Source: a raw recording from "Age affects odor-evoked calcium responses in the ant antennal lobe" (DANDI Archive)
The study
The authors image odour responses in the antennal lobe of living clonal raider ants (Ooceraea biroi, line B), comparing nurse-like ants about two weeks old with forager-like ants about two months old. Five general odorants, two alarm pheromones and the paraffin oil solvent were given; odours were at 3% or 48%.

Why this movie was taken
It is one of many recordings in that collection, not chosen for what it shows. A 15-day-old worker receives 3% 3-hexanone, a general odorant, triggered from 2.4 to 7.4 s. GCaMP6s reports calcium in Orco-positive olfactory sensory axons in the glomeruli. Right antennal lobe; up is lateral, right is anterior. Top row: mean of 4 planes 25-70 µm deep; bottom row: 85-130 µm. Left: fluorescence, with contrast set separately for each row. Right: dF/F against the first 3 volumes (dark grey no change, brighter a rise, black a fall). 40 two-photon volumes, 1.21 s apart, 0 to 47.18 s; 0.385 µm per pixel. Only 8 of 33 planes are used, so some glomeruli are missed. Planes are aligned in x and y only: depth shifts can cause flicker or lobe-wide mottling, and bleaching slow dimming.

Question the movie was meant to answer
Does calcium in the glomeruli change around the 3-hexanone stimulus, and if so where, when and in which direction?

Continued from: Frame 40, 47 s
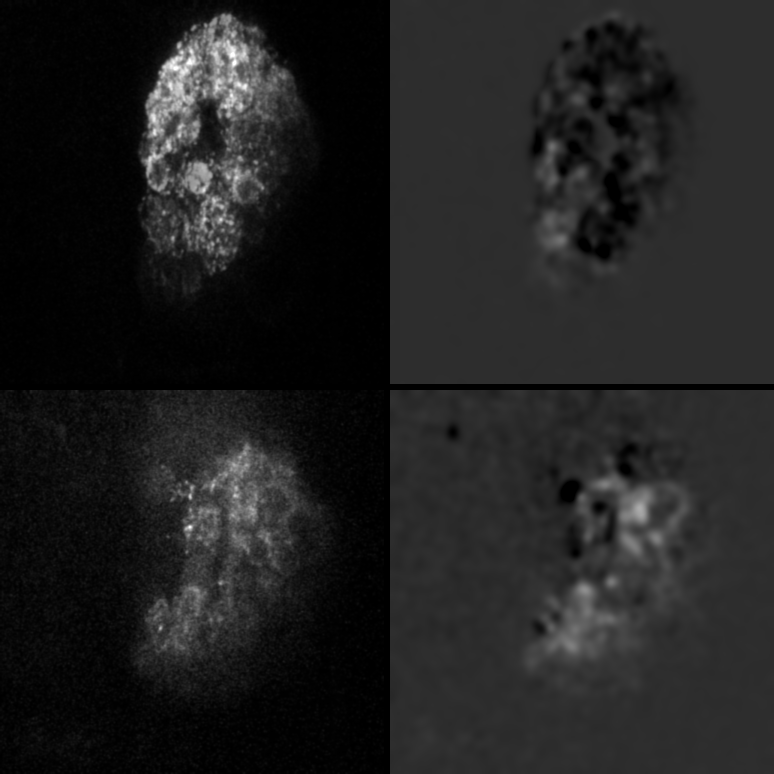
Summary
In the ant antenna, odour opens channels made of a receptor subunit and Orco. Spikes then bring calcium into axon terminals, and neurons sharing a receptor generally converge on the same glomerulus, so the set of active glomeruli can represent the odour. GCaMP6s reports this presynaptic input before the circuit processes it further.

From 0 to 4 s no coherent response appeared. By 5 s, calcium had risen in deep anterior-lateral and medial-posterior groups of terminals. Both strengthened at 6-10 s, with a weaker bridge between them, and a shallow medial-posterior patch joined by 7 s. The deep response held a plateau from about 10 to 13 s, after the trigger ended at 7.4 s, so lingering odour, prolonged receptor firing or release of stored calcium probably added to slow sensor decay.

From 16 s, calcium drained, unevenly at first, leaving a hooked band and a strip by 22 s, then more uniformly, leaving compact spots by 34 s. A step down at 38-39 s was probably mostly movement. At 47 s, weaker signal remained in both groups. Depth movement explains much of the shallow mottling, and bleaching fits the slow dimming beneath it.

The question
The movie answers where and when calcium rises clearly, but not whether it falls anywhere. Terminals in two deep regions, anterior-lateral and medial-posterior, gain calcium by 5 s, after the 2.4 s trigger. The rise is strong at 7 s, plateaus at about 10-13 s, narrows by 22 and 34 s, and is incomplete in recovery at 47 s. A weaker shallow medial-posterior rise follows the same course (7-34 s). Two smaller shallow rises, posterior-lateral and anterior-lateral, begin at about 5 s.

Other recordings help. In a second 3-hexanone trial of this ant, the same regions rise at the same time, peak at about 10 s and return to near baseline by about 38 s. An alarm pheromone at the same 3% raises the deep lobe by less than 10% on average, against roughly 50% here, and leaves the medial-posterior patch silent, so shared air flow or solvent cannot explain the main response. The two smaller shallow rises appear with the alarm pheromone too, so they are not specific. Two other young ants gave much weaker deep responses to 3-hexanone, so amplitude varies between ants or sampled planes.

No convincing inhibition appears. Shallow falls are mottled and fluctuate together. The clearest deep dark spot accompanies shifted puncta, although it recurs in the second 3-hexanone trial, so an odour-linked fall or odour-evoked brain movement is not excluded. Averaged planes prevent a count of glomeruli.

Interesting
1. Glomeruli recover unequally early on. By 24-29 s some sites keep about a third of their peak and others nearly two thirds, and the map of this is partly repeated in the second trial. After 28 s decay is nearly uniform. Receptor sensitivity to residual odour, calcium clearance or store release may differ; in fruit flies a 5 s odour recruits stored calcium and gives terminal signals lasting tens of seconds [PMC3226658]. I am moderately confident of the difference, less of its cause, because movement, bleaching and saturation contribute. Tests: measure odour at the antenna, vary dose and pulse length, block store release, and record sensory spikes.

2. Responders cluster in neighbouring deep glomeruli. In carpenter ants, aliphatic odours including ketones also activate particular glomerular clusters, measured in projection neurons [PMC2841603]. Receptors tuned to similar ketones may map close together, perhaps reflecting related receptor genes. Clustering is fairly certain, since it repeats, but its basis is speculative and blur could exaggerate it. Tests: image all planes with a ketone series, and map receptors to glomeruli.

3. Some anterior responders begin as rings (5-6 s) and fill in by 10 s, and several glomeruli have bright rims at rest. Terminals may be concentrated in the shell, as in honeybees, where many sensory axons branch mainly in the outer part of each glomerulus [PMC4148592], with cores filling later. Confidence in the delayed filling is low, since depth blur could do this. Tests: fast single-plane imaging with a calcium-insensitive axon marker, and electron microscopy of synapses.

